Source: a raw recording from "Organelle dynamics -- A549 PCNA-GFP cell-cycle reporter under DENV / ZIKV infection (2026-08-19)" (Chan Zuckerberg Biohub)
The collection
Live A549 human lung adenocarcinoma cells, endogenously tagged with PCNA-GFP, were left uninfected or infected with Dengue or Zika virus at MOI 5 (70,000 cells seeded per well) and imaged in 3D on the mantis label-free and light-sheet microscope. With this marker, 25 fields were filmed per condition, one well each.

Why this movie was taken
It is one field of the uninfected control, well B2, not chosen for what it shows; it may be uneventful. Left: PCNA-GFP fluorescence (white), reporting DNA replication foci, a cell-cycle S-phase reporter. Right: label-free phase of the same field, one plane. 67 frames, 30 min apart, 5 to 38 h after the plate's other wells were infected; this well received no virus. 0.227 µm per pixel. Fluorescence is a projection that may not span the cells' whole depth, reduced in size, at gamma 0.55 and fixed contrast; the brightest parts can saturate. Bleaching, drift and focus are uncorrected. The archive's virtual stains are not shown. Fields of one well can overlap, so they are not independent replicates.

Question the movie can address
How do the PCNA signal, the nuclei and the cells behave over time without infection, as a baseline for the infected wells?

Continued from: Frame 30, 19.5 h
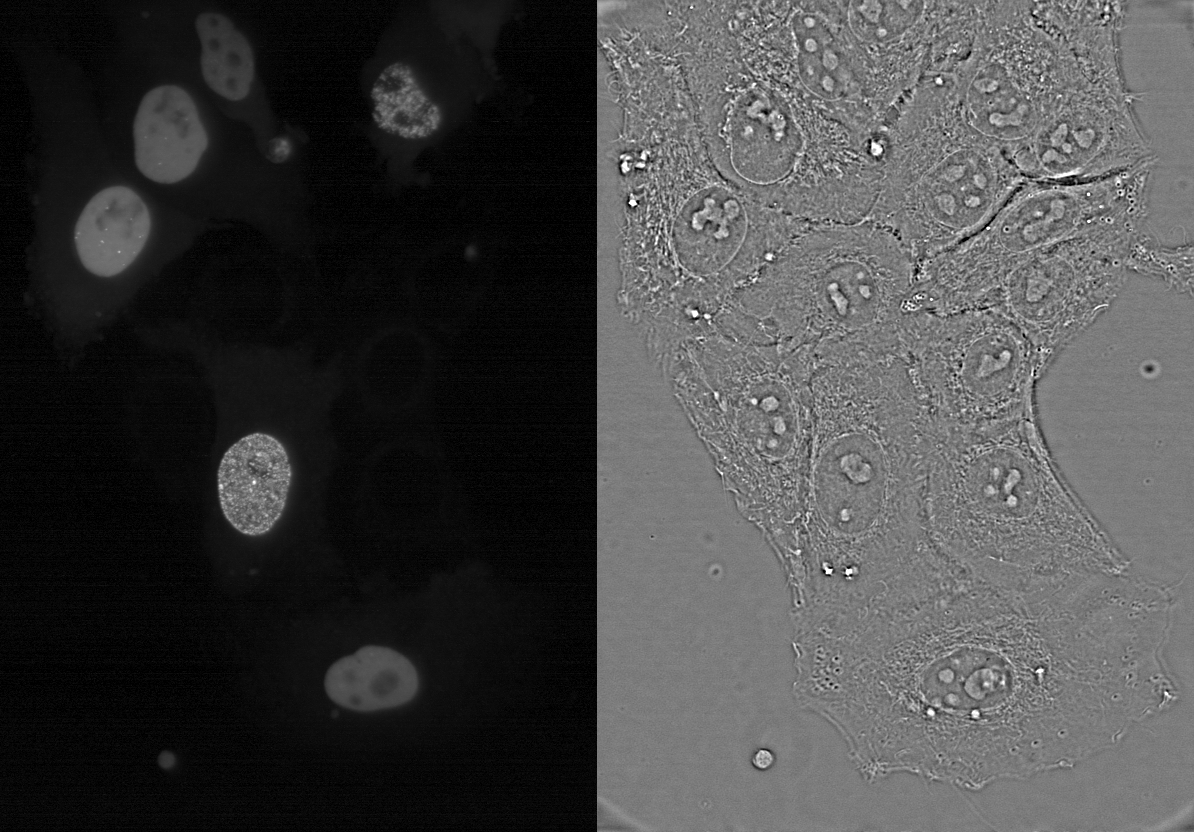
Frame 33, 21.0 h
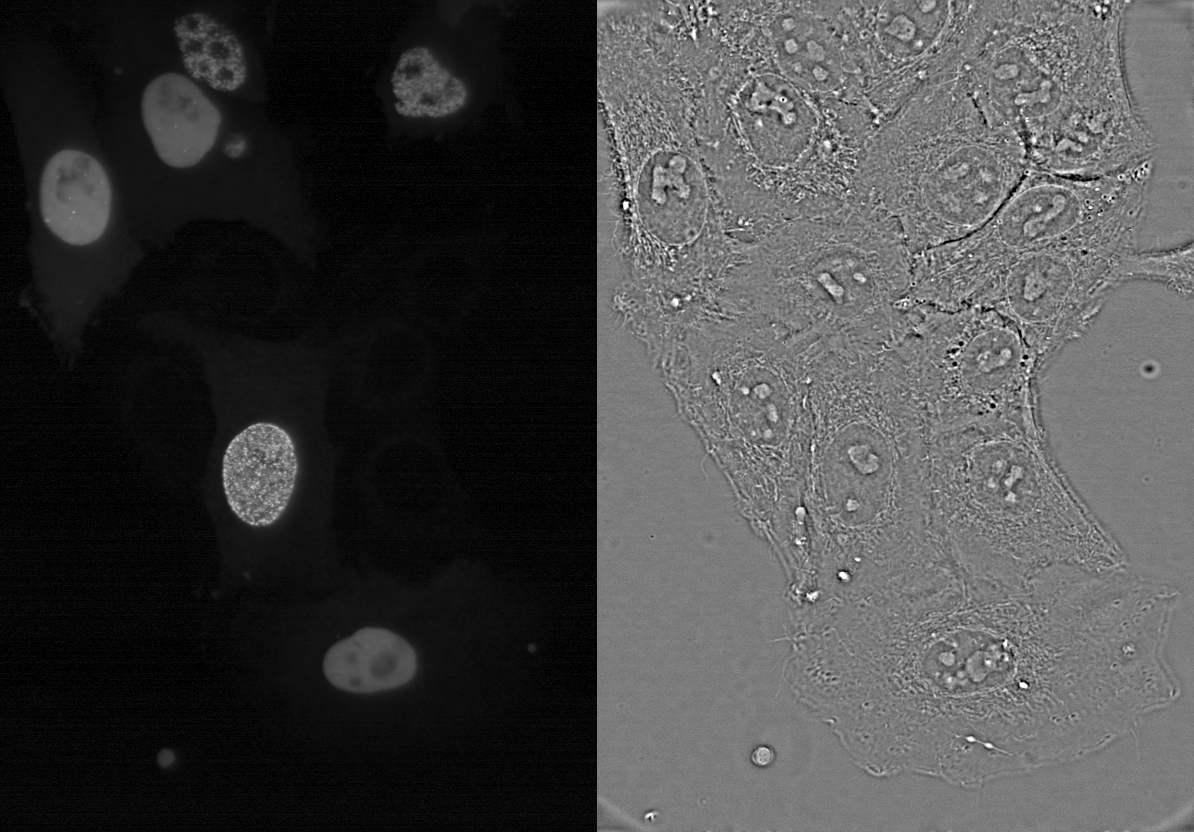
The second apparent daughter of the 12.5 h division has now entered S phase. Its PCNA was smooth around clear nucleoli at 19.5 h, had gathered into bright foci by 20.0 h, and remained clustered outside the nucleoli. If the pairing is right, G1 lasted about 6 to 7 h and the sisters started replicating about 1.5 h apart, so their timing diverged although they share a mother. The first daughter's coarse foci are filling in to a denser mesh, perhaps as more origins fire, repeating the sequence seen after 10.5 h.

The migrating cell and its upper neighbour keep mostly diffuse PCNA with a few residual points, consistent with G2. The neighbour has gone 4.5 h since bulk unloading without mitosis, against about 3 h in the first cell, so G2 length varies. The migrating cell's nucleus moved outward with its body.

The older S-phase nucleus stays densely speckled after 11 h, and the lowest stays smooth. No cell divided or visibly died.

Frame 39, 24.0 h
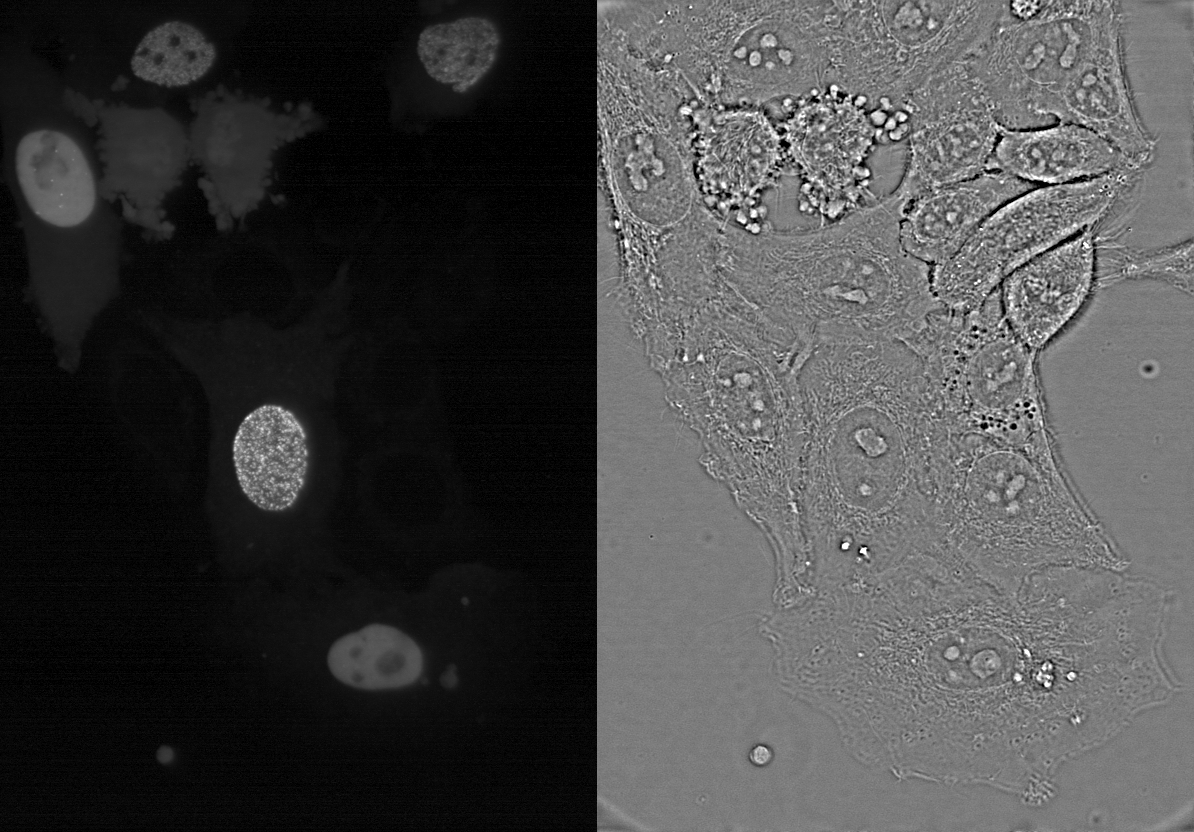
Three cells divided in 3 h, one PCNA-positive and two GFP-dark. The migrating cell's upper neighbour was still flat at 23.0 h. By 23.5 h it was a sphere with PCNA diluted through it, so its nuclear envelope had broken down, and a thin PCNA-poor line across it probably marks the metaphase plate. By 24.0 h it had become two cell bodies covered in blebs, where pressure probably pushes membrane off a weakened cortex; in other cells actomyosin is lost from the poles at this stage [PMC8490981]. Their pairing right after rounding argues against apoptosis. Its G2, counted from bulk PCNA unloading, lasted about 7 h, more than twice the first cell's 3 h on the same measure.

Near the island's free edge, one GFP-dark cell rounded at 22.0 h and another at 23.0 h, and each was a pair 30 min later. Two neighbours then thickened and narrowed; the outer one has lost its nucleoli and holds a clump that looks like condensing chromosomes, so it is probably entering mitosis too.

Both S-phase sisters' foci became finer and more even, extending the coarse-to-fine sequence. The older S-phase nucleus remains speckled after 14 h, the migrating cell is still in apparent G2, and the lowest nucleus stays smooth.

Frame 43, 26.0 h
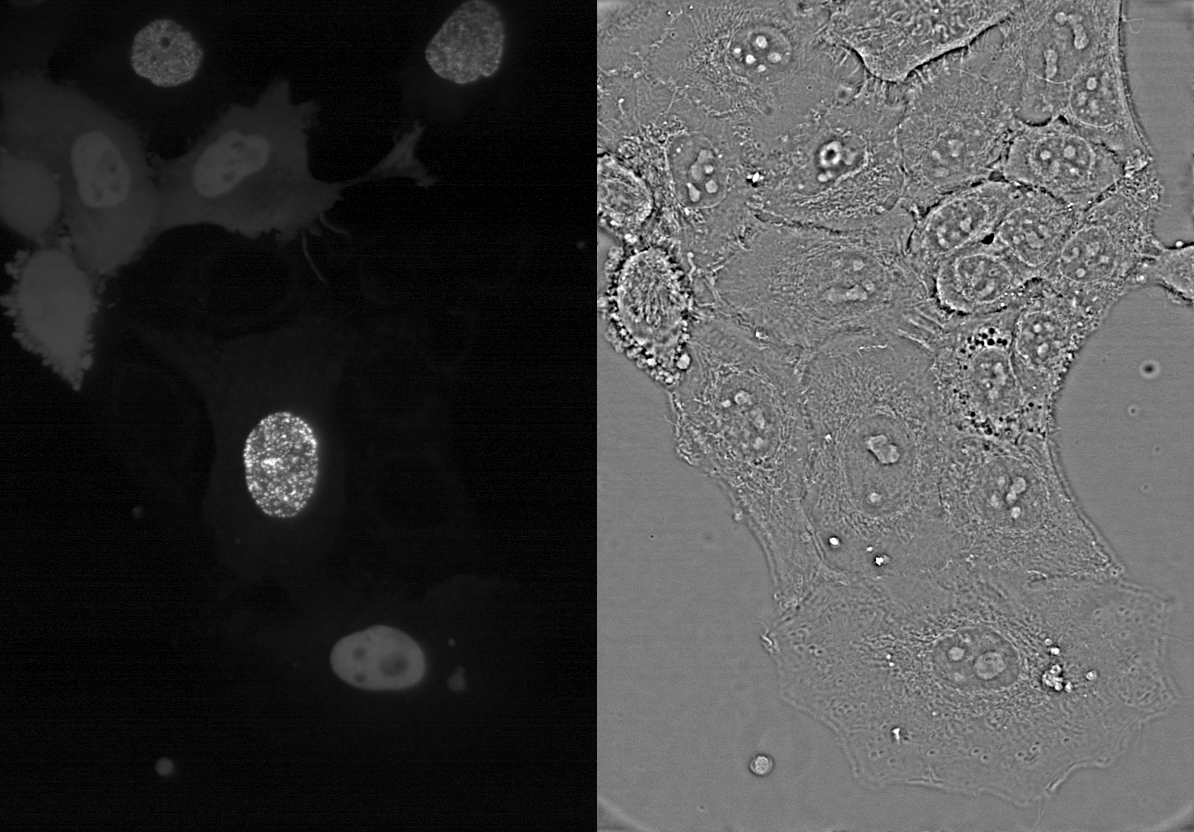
The migrating cell has now divided. Its nucleus was intact and smooth, with a few residual points, at 24.5 h; by 25.0 h PCNA filled a still-elongated cell, so the nuclear envelope broke down before rounding was complete. The cell was round on retraction fibres at 25.5 h and split into two bodies by 26.0 h, one still blebbing. Its G2 from bulk PCNA unloading lasted about 6 to 6.5 h, close to its neighbour's, making the first cell's short G2 the outlier.

The neighbour's daughters re-formed nuclei by 24.5 h and are regaining PCNA and dark nucleoli as they import it. Their blebs gave way to spreading protrusions, confirming cytokinesis rather than death. Near the free edge both thickened GFP-dark cells divided, becoming pairs by 24.5 h and 25.0 h, and all four daughters had nuclei with several nucleoli by 25.5 to 26.0 h. At the top edge another GFP-dark cell drew back onto retraction fibres at 26.0 h, probably rounding for mitosis out of view.

The older S-phase nucleus, about 16 h after onset, now has coarser foci, with a persistent cluster beside a nucleolus and more along the rim, fitting mid S. The younger sisters remain speckled and the lowest nucleus smooth.

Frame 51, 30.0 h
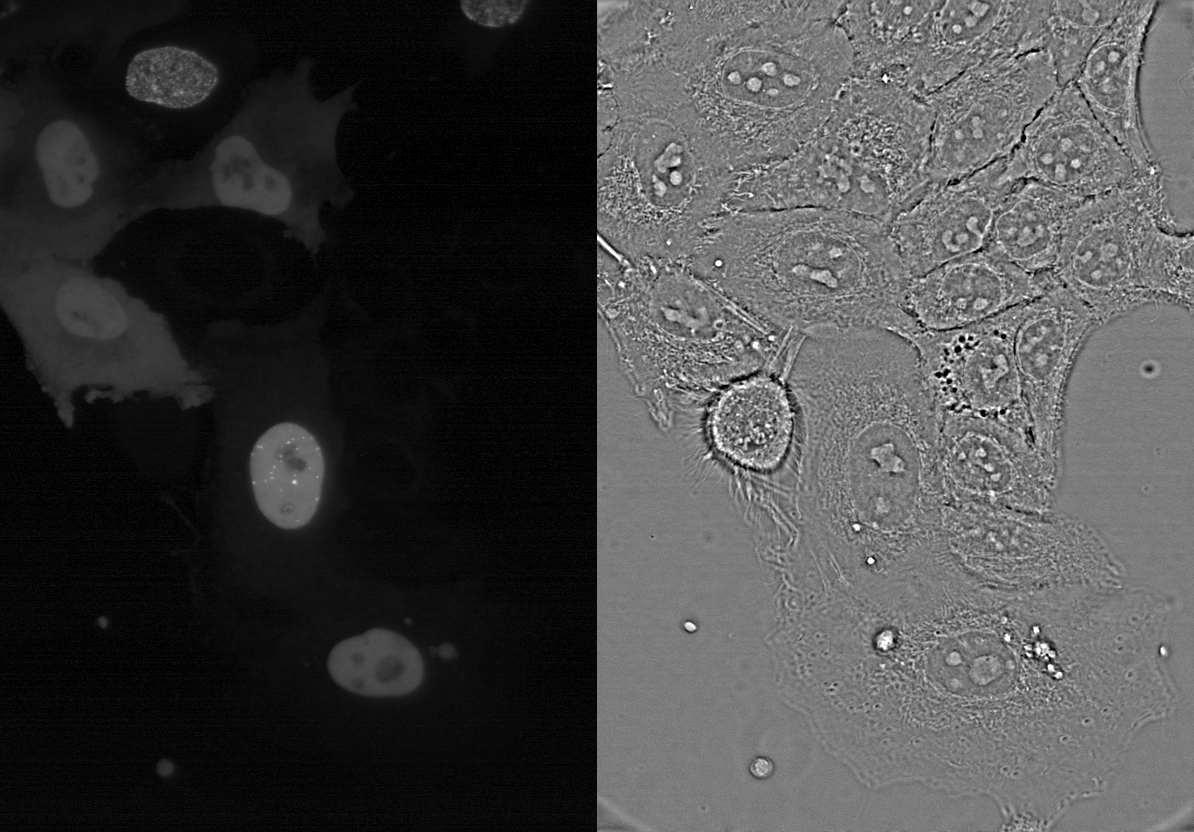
The older S-phase nucleus has finished bulk replication and is probably entering G2. Its PCNA foci grew fewer, larger and brighter through 28.5 h, the late-S pattern. They were sparse in brightening nucleoplasm by 29.5 h, and only small points remain at 30.0 h. With onset near 10.0 h, S phase lasted about 20 h, far longer than the 7.2 h measured in HeLa [PMC3447815], but unloading the last clamp took only about 1.5 h. The long stretch was the finely speckled stage, which coarsened very slowly, perhaps reflecting slow forks or mild replication stress.

Two more GFP-dark cells entered mitosis. One was round at 28.5 h with a bar of chromosomes across its middle, a metaphase plate, and was already two daughters at 29.0 h; both were flat with new nucleoli by 29.5 h. The other, at the outer edge, had lost clear nucleoli by 29.5 h and is now round on retraction fibres.

The migrating cell's visible daughter had a re-formed nucleus by 26.5 to 27.0 h, is importing PCNA and has spread, though its margin stays ragged. Its neighbour's daughters remain smooth, in G1, and one nucleus has become indented. The S-phase sisters stay speckled; the lowest nucleus, smooth for 25 h.

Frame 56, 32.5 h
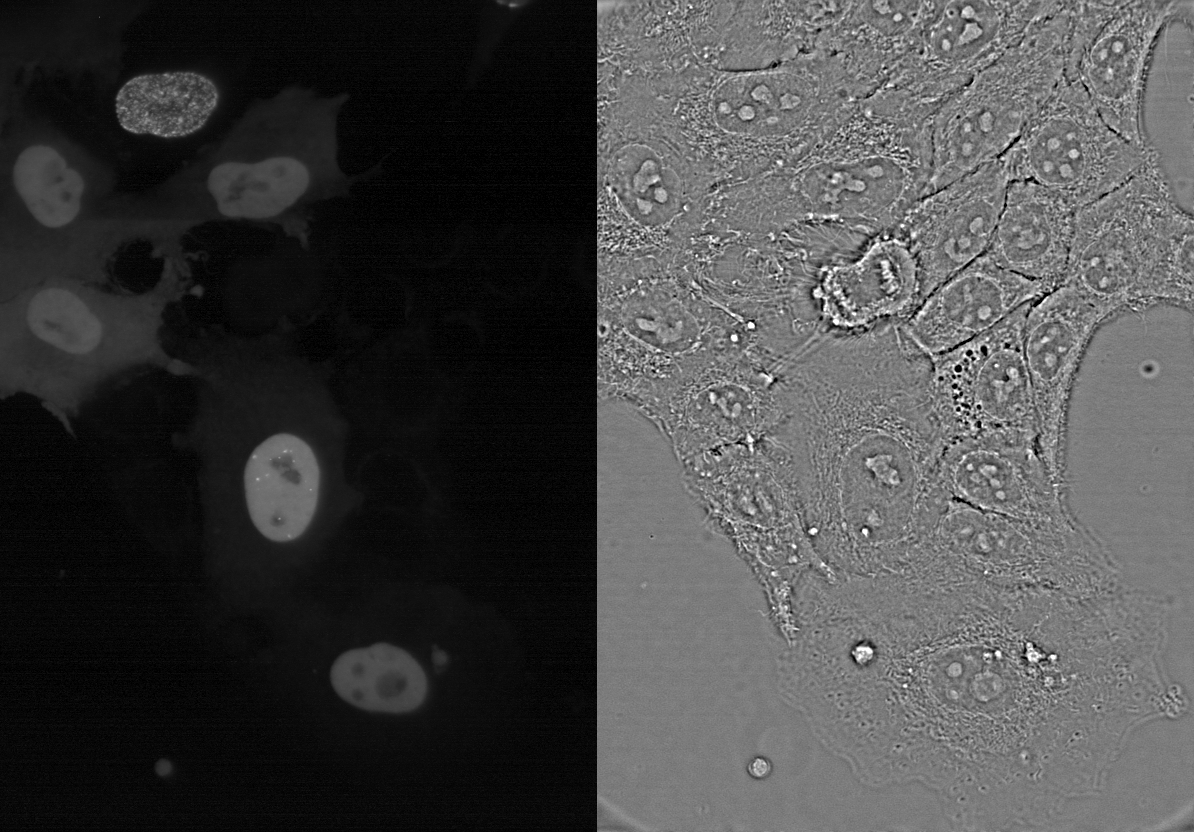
A GFP-dark cell in the middle of the island is dividing, and this time chromosome separation itself is caught. It was flat with clear nucleoli at 31.5 h; by 32.0 h it was granular and had lost nucleoli, as expected around late prophase or nuclear envelope breakdown. By 32.5 h it had pulled in and narrowed at the waist, with two parallel chromosome plates, so it is in anaphase with the cleavage furrow closing. As it withdrew, PCNA-positive neighbours pushed ragged lamellae into the vacated space, probably keeping the sheet closed.

The rounded outer-edge cell completed division: one daughter was already spreading at 30.5 h, and both were flat by 31.0 h.

The older S-phase nucleus keeps smooth PCNA with a few points that thinned out after 30.0 h but have not gone, supporting G2. The S-phase sister still fully in view, the later of the two to start, is densely speckled about 12.5 h after onset, so this long stage is not unique to the older nucleus; its sister, nearly out of view at the top edge, is still focal. The newer PCNA-positive daughters remain smooth, in apparent G1, and the lowest nucleus is unchanged. No cell visibly died.

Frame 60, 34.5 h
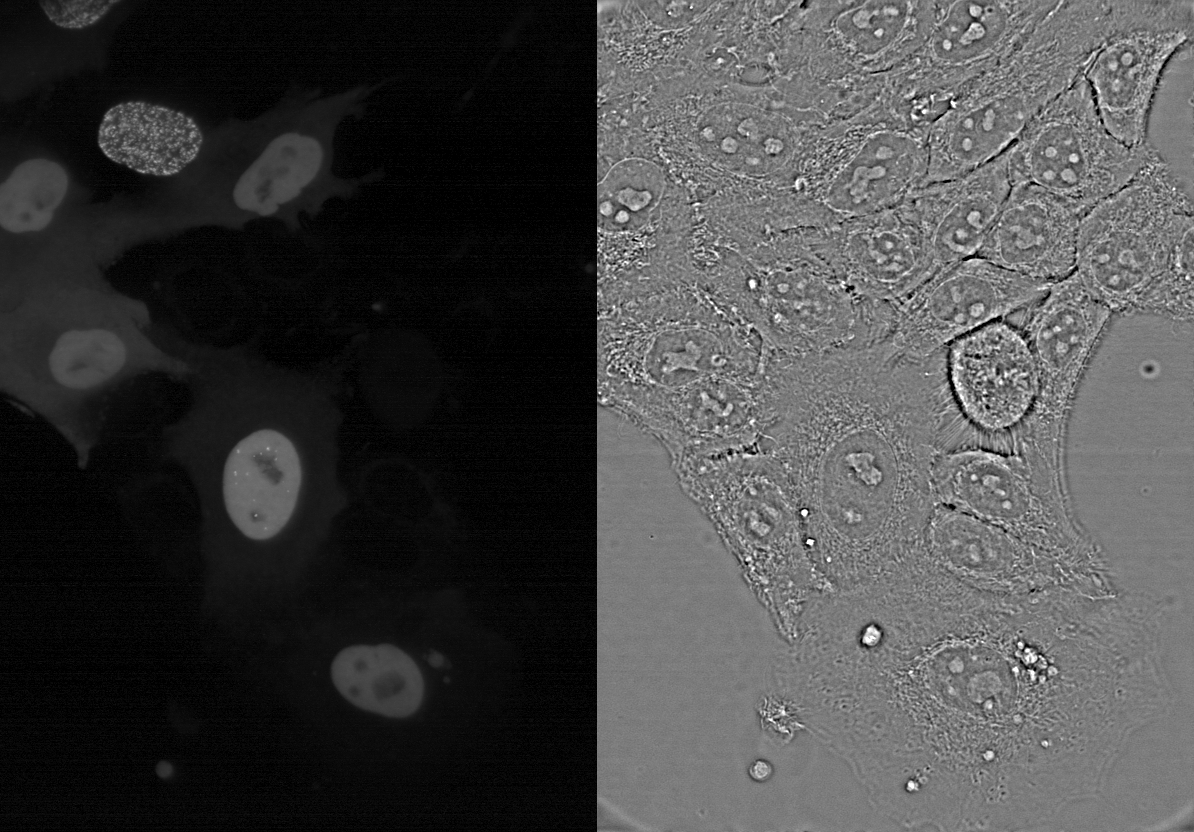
The GFP-dark anaphase cell has completed division, and its daughters are rebuilding interphase structure. By 33.0 h two bodies lay side by side and were already flattening; by 33.5 h each had a nucleus with several small nucleoli, now clearer, as ribosomal-gene transcription probably resumes. The PCNA-positive neighbours' ragged lamellae drew back as the daughters spread, so the sheet filled the mitotic gap only temporarily.

A vesicle-laden GFP-dark cell near the free edge is entering mitosis. Its nucleus was still visible at 34.0 h while its borders thickened; by 34.5 h it was round on retraction fibres, granular and without nucleoli.

The visible S-phase sister's foci are becoming coarser, with darker nucleoplasm between them and more at the rim, fitting mid S about 14.5 h after onset. Another replicating nucleus has come into view at the top edge, far from where the first sister left, so it belongs to a different cell. The older nucleus keeps its residual points about 5 h after bulk unloading, and G2 remains likely. The newer daughters and lowest nucleus stay smooth. No cell visibly died.

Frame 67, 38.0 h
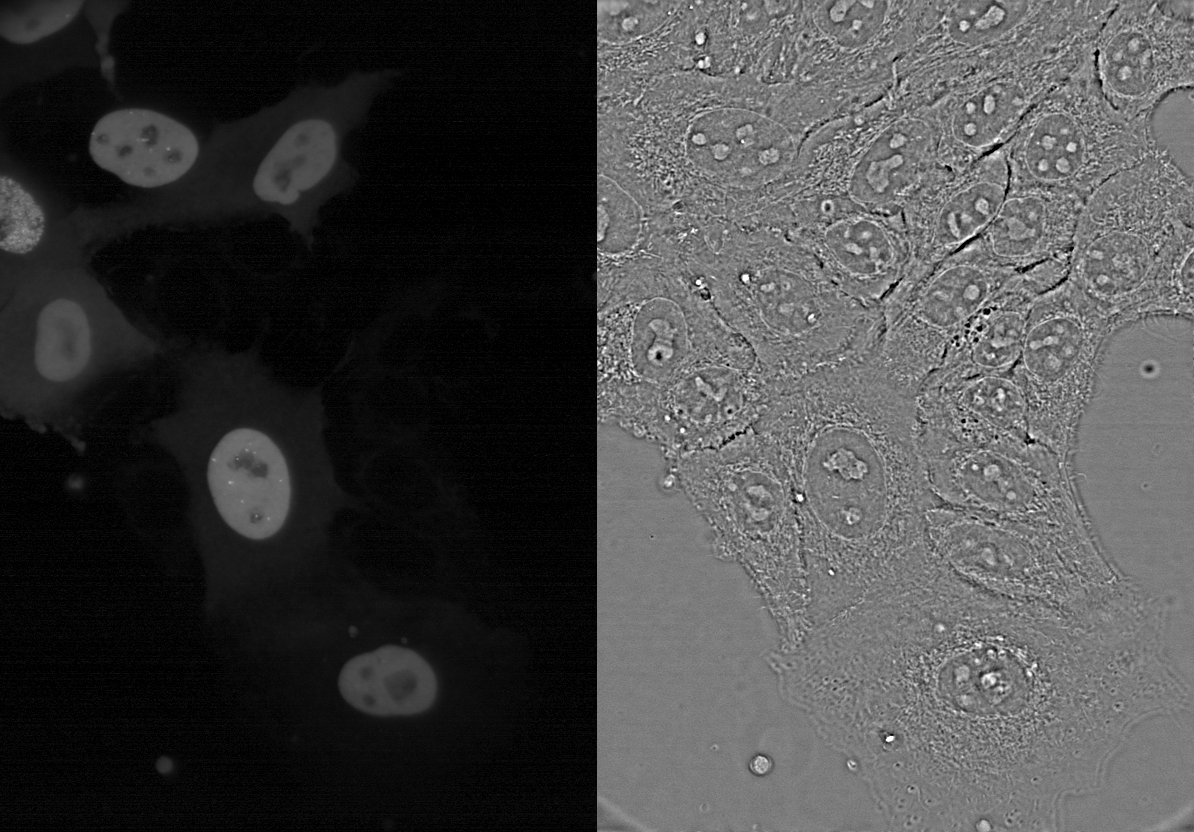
The visible S-phase sister has finished bulk replication and is probably entering G2. Its PCNA foci grew steadily fewer and larger until 37.5 h, then almost all dispersed into a bright nucleoplasm by 38.0 h, so most of the late-S clamp was unloaded within about 30 min. With onset at 20.0 h, S phase lasted about 18 h. The unrelated nucleus at the top edge passed through the same late pattern and was smooth by 37.5 h.

A newer daughter, near the edge of view, entered S: its smooth PCNA turned grainy at 35.5 h and formed foci by 36.0 h. It comes from the migrating cell's upper neighbour, which divided at 24.0 h, so G1 lasted about 11.5 h, far longer than in the earlier sisters; its own sister is still smooth.

The rounded GFP-dark cell had divided by 35.0 h, and its daughters, both vesicle-laden, flattened and rebuilt nucleoli. The older nucleus keeps its residual points 8 h after bulk unloading, perhaps as lingering repair sites. The lowest stays smooth after 33 h, although its nucleus has grown by about a quarter, while granules gather around it. This baseline combines variable cycle timing, repeated successful divisions and no visible death.

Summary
These A549 cells form an unsynchronised, attached and proliferating sheet. PCNA reports replication by moving between a diffuse nuclear pool and clamps loaded at forks, and it spreads through the cell when the nuclear envelope breaks down. The large round nucleus finished S phase by about 10 h and its cell was in metaphase at 12.5 h. Its daughters entered S at about 18.5 and 20 h; the second finished by 38 h. Two neighbours, already replicating at 5 h, unloaded most clamp at 16–18.5 h and divided at 24 and 26 h. Another nucleus replicated from about 10 to 30 h, growing by roughly a third, then held smooth PCNA, fitting G2. A daughter of the 24 h division entered S at about 35.5 h. The lowest nucleus never formed replication foci. At least nine GFP-dark cells also divided, from 6 to 35 h. Each dividing cell rounded or drew in, split and respread, usually within 1–2 h, while neighbours remodelled their lamellae and the island became more crowded.

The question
The movie answers this partly. As a qualitative baseline it is clear: PCNA moves from smooth to focal and back (11.0, 19.5, 30.0 and 38.0 h), nuclei rebuild nucleoli after division, and cells spread, divide and show no visible death. The frames at 5.5, 12.5–14, 23.5–26, 28.5 and 32.5 h show mitoses. Timing rests on few cells: two S phases lasted about 18 and 20 h, against 7.2 h reported for HeLa [PMC3447815]; G2, counted from bulk unloading, lasted about 3, 6.5 and 7 h; G1 about 5–6, 6–7 and 11.5 h. Another field of the same well also shows S phases of about 14–20 h, so slow replication is not peculiar to these cells. Many cells lack visible PCNA-GFP and others left view. One field gives no rates, and infection effects require the other wells.

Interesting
1. Several nuclei began S with bright, coarse foci that later became a fine speckle (10.5, 18.5 and 20 h), and nuclei in another field of this well do the same. Early replication may start in clustered origins before more fire. The sequence is fairly certain, its cause is not. Pulse EdU in newly focal nuclei and image by confocal every few minutes.

2. The older S-phase nucleus kept PCNA points for 8 h after bulk unloading, following a 20 h S phase. The migrating cell kept some too, for 6 h, and still divided, so such points do not by themselves block mitosis; a control nucleus in another field shows them as well. They could mark repair, incomplete replication or slow unloading, and light or the tag may contribute, as they may to the long S phases. I am confident they persist, not what they are. Test with EdU, RPA, γH2AX and 53BP1 staining, DNA fibres, and reduced light.

3. The lowest, broadly spread cell stayed smooth for 33 h without dividing, while its nucleus grew by about a quarter and granules gathered around it. Quiescence, senescence or G2 arrest are possible; absence of S phase is likely, the state uncertain. It kept nuclear PCNA, whose loss marks cell-cycle exit in some cell types but not in HeLa [PMC5464964], so the reporter cannot decide. Measure DNA content, Ki-67, p21, CDK2 activity and senescence-associated β-galactosidase.

